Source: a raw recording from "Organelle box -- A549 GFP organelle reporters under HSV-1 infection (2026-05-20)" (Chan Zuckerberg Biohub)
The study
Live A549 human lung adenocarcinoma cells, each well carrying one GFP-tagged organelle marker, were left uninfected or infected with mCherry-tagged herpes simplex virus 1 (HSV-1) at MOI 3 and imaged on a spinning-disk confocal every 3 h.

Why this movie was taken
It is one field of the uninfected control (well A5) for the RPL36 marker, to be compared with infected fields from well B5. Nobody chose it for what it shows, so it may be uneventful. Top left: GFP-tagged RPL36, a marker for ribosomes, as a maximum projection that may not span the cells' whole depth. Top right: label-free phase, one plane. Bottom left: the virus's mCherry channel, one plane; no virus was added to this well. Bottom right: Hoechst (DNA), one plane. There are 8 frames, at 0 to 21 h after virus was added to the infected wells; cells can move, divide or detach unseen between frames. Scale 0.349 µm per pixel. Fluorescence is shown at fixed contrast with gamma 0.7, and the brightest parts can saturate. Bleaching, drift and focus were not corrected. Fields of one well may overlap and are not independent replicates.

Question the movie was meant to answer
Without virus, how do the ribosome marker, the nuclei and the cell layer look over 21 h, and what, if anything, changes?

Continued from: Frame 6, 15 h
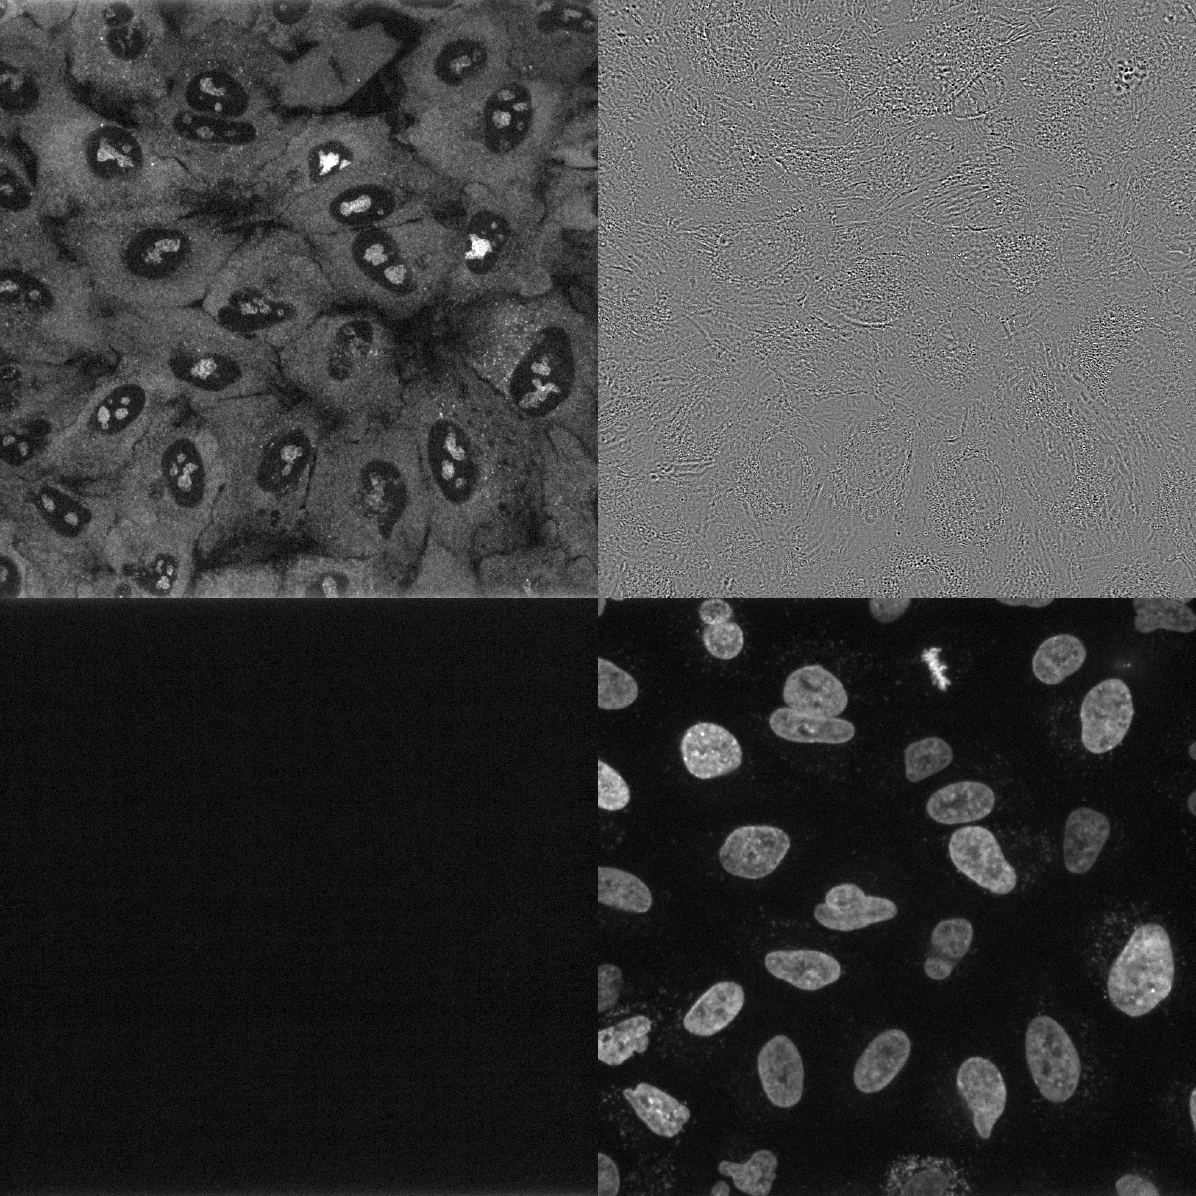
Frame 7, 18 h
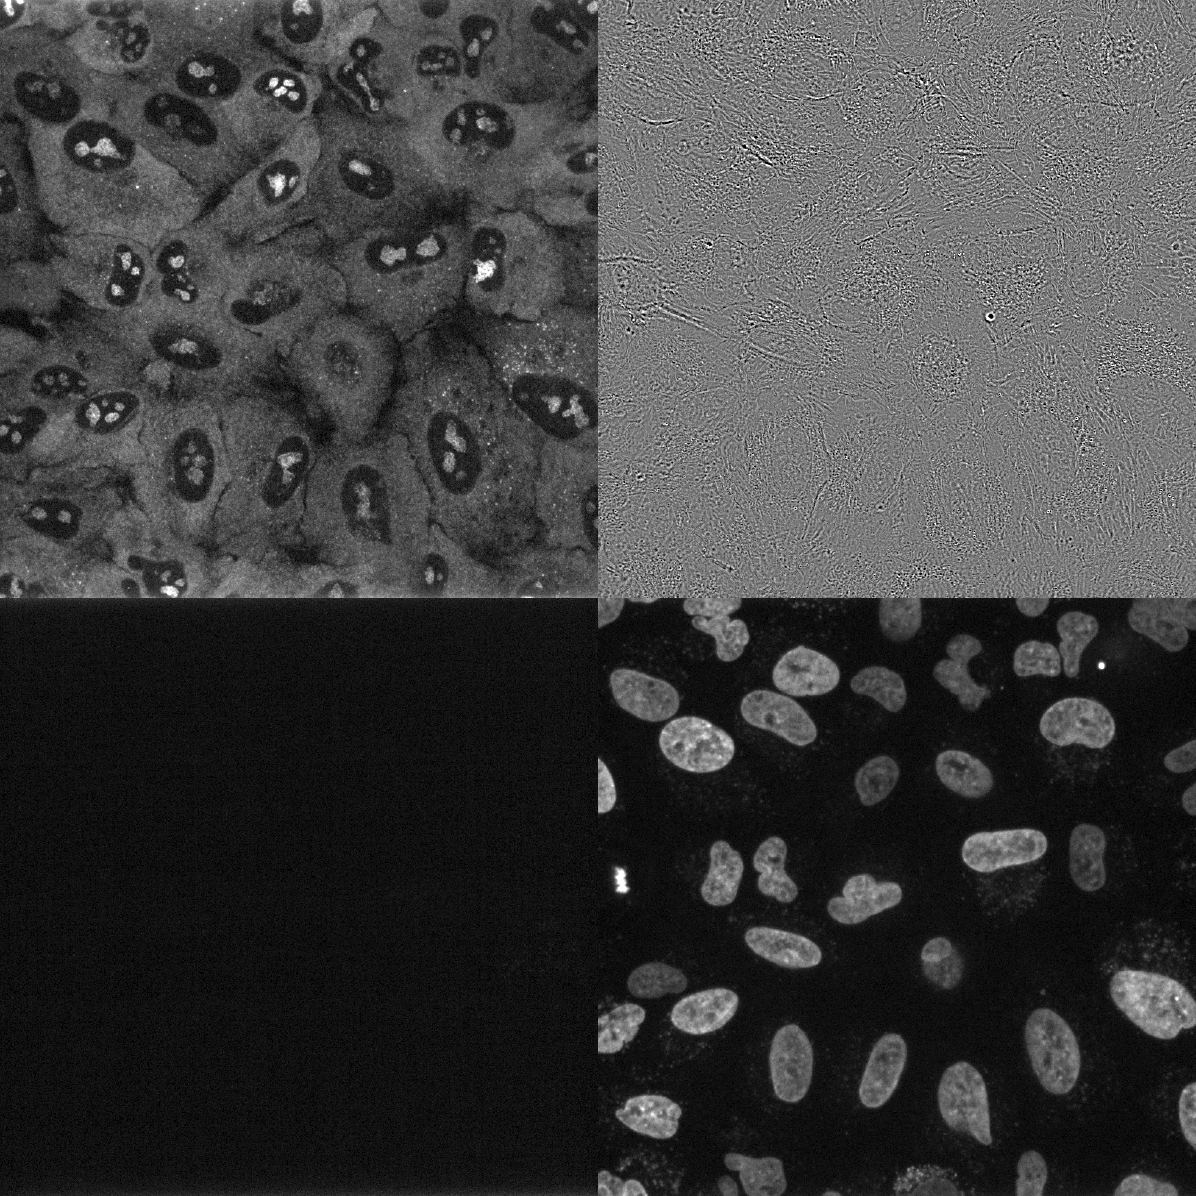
Several cells have divided within the closed sheet, so contact has not stopped proliferation. The metaphase cell at the top has very probably divided: its plate is gone, and two nuclei flank its position. One is bean-shaped with bright, rounded RPL36 bodies; the other is strongly lobed and its bodies are much dimmer, so sisters need not rebuild nucleoli equally. Left of centre, two nuclei replace one oval, and their RPL36 bodies are brighter than the mother's were. At the upper right a pair stands where one oval lay at 15 h, and is very probably a third set of daughters. At the upper left, two touching nuclei that were small, round and speckled at 15 h are now strongly lobed, so they may have divided too. At the left edge, another cell has reached metaphase, with a compact Hoechst plate and no RPL36-dark nucleus.

Lobed shapes recur among these probable daughters, perhaps from uneven envelope reassembly or mechanical deformation.

The cell near the centre whose nucleus has a small lobe has contracted from its neighbours. RPL36 now largely obscures its nuclear outline and nucleoli, but its DNA is uncondensed. The cell has probably thickened, letting cytoplasm overlap the nucleus in projection; early stress or mitotic rounding remain possible. mCherry stays blank.

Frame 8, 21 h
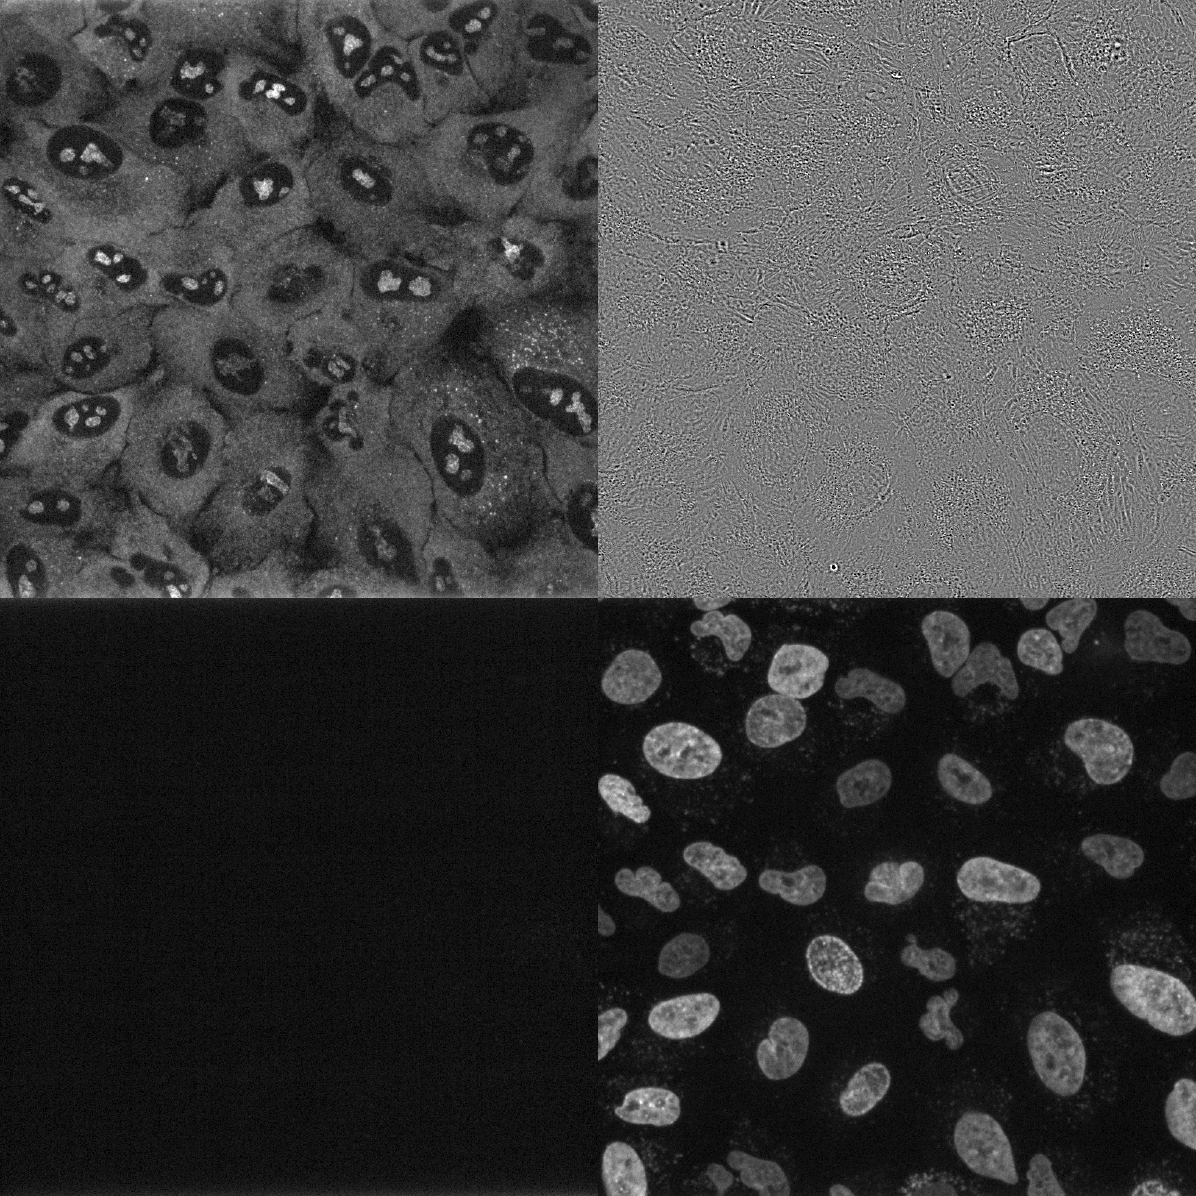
The cells keep dividing in the closed sheet. The contracted cell near the centre has very probably completed mitosis: two small, lobed nuclei replace its single nucleus, so the 18 h contraction was more likely mitotic rounding than stress. The left-edge metaphase plate is gone, and a lobed nucleus nearby is probably one daughter; the other may lie partly outside the field. Lobing recurs in these new nuclei and in one at the top, which makes uneven envelope reassembly after mitosis plausible, though crowding may add to it.

Nucleoli now look different by cell-cycle history. Several recent daughters hold compact, rounded RPL36 bodies, consistent with rebuilt nucleoli. Left of centre, an oval nucleus has become finely speckled and bright-rimmed in Hoechst while its RPL36 bodies have faded to about half and turned diffuse, suggesting early prophase. Two nuclei at the upper left and one below it also carry faint, loose RPL36 bodies without obvious DNA condensation. They may be approaching division, but lower ribosome assembly is equally possible. RPL36 partly overlies the lower one, probably because that cell is thickening.

mCherry stays blank: over 21 h the uninfected layer closes and proliferates, and its nucleolar and nuclear changes need no virus.

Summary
These A549 cells sustain growth by making ribosomes. RPL36 marks pools in nucleoli, where large subunits are assembled, and in cytoplasm, where ribosomes translate. At 0 h the cells form an open layer. They spread and migrate, shrinking the gaps in phase from about 16% of the field to 7% at 3 h, 1% at 6 h and none by 9 h, with thin lamellae apparently advancing ahead of ribosome-rich cytoplasm.

Division then becomes more evident. A daughter pair appears at 12 h, metaphase is captured at 15 and 18 h, at least three probable pairs are present at 18 h, and more daughters and an early prophase nucleus appear at 21 h. Visible nuclei rise from about 27 to about 45, counting those cut by the field edge; migration may contribute.

In metaphase, RPL36 loses its nucleolar bodies and spreads through the cell. By the next frame, presumed daughters hold RPL36 bodies, consistent with rebuilt nucleoli. Other nuclei bend, notch and round up again, probably under mechanical load. One flower-shaped nucleus at 9 h becomes two bodies with nearly equal Hoechst at 12 h, separate by 15 h, so late-separating or overlapping sisters are likely; a binucleate cell remains possible.

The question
Largely answered for this field. Without virus, RPL36 stays cytoplasmic, mainly nucleolar and sparse in interphase nucleoplasm; 0, 6 and 12 h show this well. It changes mainly around mitosis (15 and 18 h) and where cells thicken, and by 21 h some interphase nuclei have faint, loose nucleoli. Most nuclei remain smooth and oval, but notched or lobed ones occur from 0 h and are more evident at 21 h. The layer closes by 9 h and keeps proliferating, without clear death. mCherry stays at background.

Two other uninfected fields of this well also lost most of their gaps and gained nuclei. Lobed nuclei increased clearly in one but not the other, so that rise is variable. In one infected field mCherry was plain by 12 h, cells retracted, gaps reopened to about 15% and nuclei did not increase. Infected cells should be compared at matched times and cell-cycle stages. Cytoplasmic RPL36 dims by about 30% here, mostly before 9 h, and also falls in the other uninfected fields. Bleaching, focus or thickness may contribute, so ribosome abundance cannot be judged.

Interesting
1. Several probable daughters have strongly lobed nuclei (12, 18 and 21 h). Chromosome segregation errors, uneven envelope reassembly, or stress from Hoechst and illumination could cause this. Strong excitation light disturbs mitosis in other human cells [PMC10620154], and peroxide during mitosis disrupts envelope reassembly and deforms nuclei [PMC6548778]. The link to division is moderately sure; the cause is not. Image H2B and lamin every few minutes, with and without Hoechst and with reduced light.

2. The 12 h daughters carry unusually bright RPL36 bodies, but their mother was already bright at 9 h and together they hold about what she did. The signal then rises by at least a third at 15 h and falls by 21 h. The left-of-centre division differs: its daughters' bodies are brighter than the mother's. Nucleoli may therefore fill in early G1, either with assembling subunits or with unassembled RPL36; in HeLa cells ribosomal proteins are made in excess and the surplus is degraded in the nucleus [PMC1885954]. I am fairly sure of the brightness, though saturation hides its full size, and less sure of the meaning. Measure three-dimensional RPL36 signal without saturation alongside EU-labelled ribosomal RNA, with RNA polymerase I inhibition and proteasome inhibition as separate tests.

3. A cell with a very large nucleus at the right carries many cytoplasmic puncta in the RPL36 channel from 6 h, when it enters the field, through 21 h. The puncta coincide with puncta in the Hoechst channel and weakly in mCherry, which favours autofluorescent or dye-loaded lysosomes over ribosome-specific granules. Cytoplasmic Hoechst puncta also become several times more numerous across the field, so dye may accumulate in vesicles. Its high Hoechst content suggests polyploidy; senescence is a guess. I am moderately sure that the puncta are not RPL36-specific. Test with untagged cells, cells without Hoechst, LAMP1 co-staining, DNA content and senescence markers.

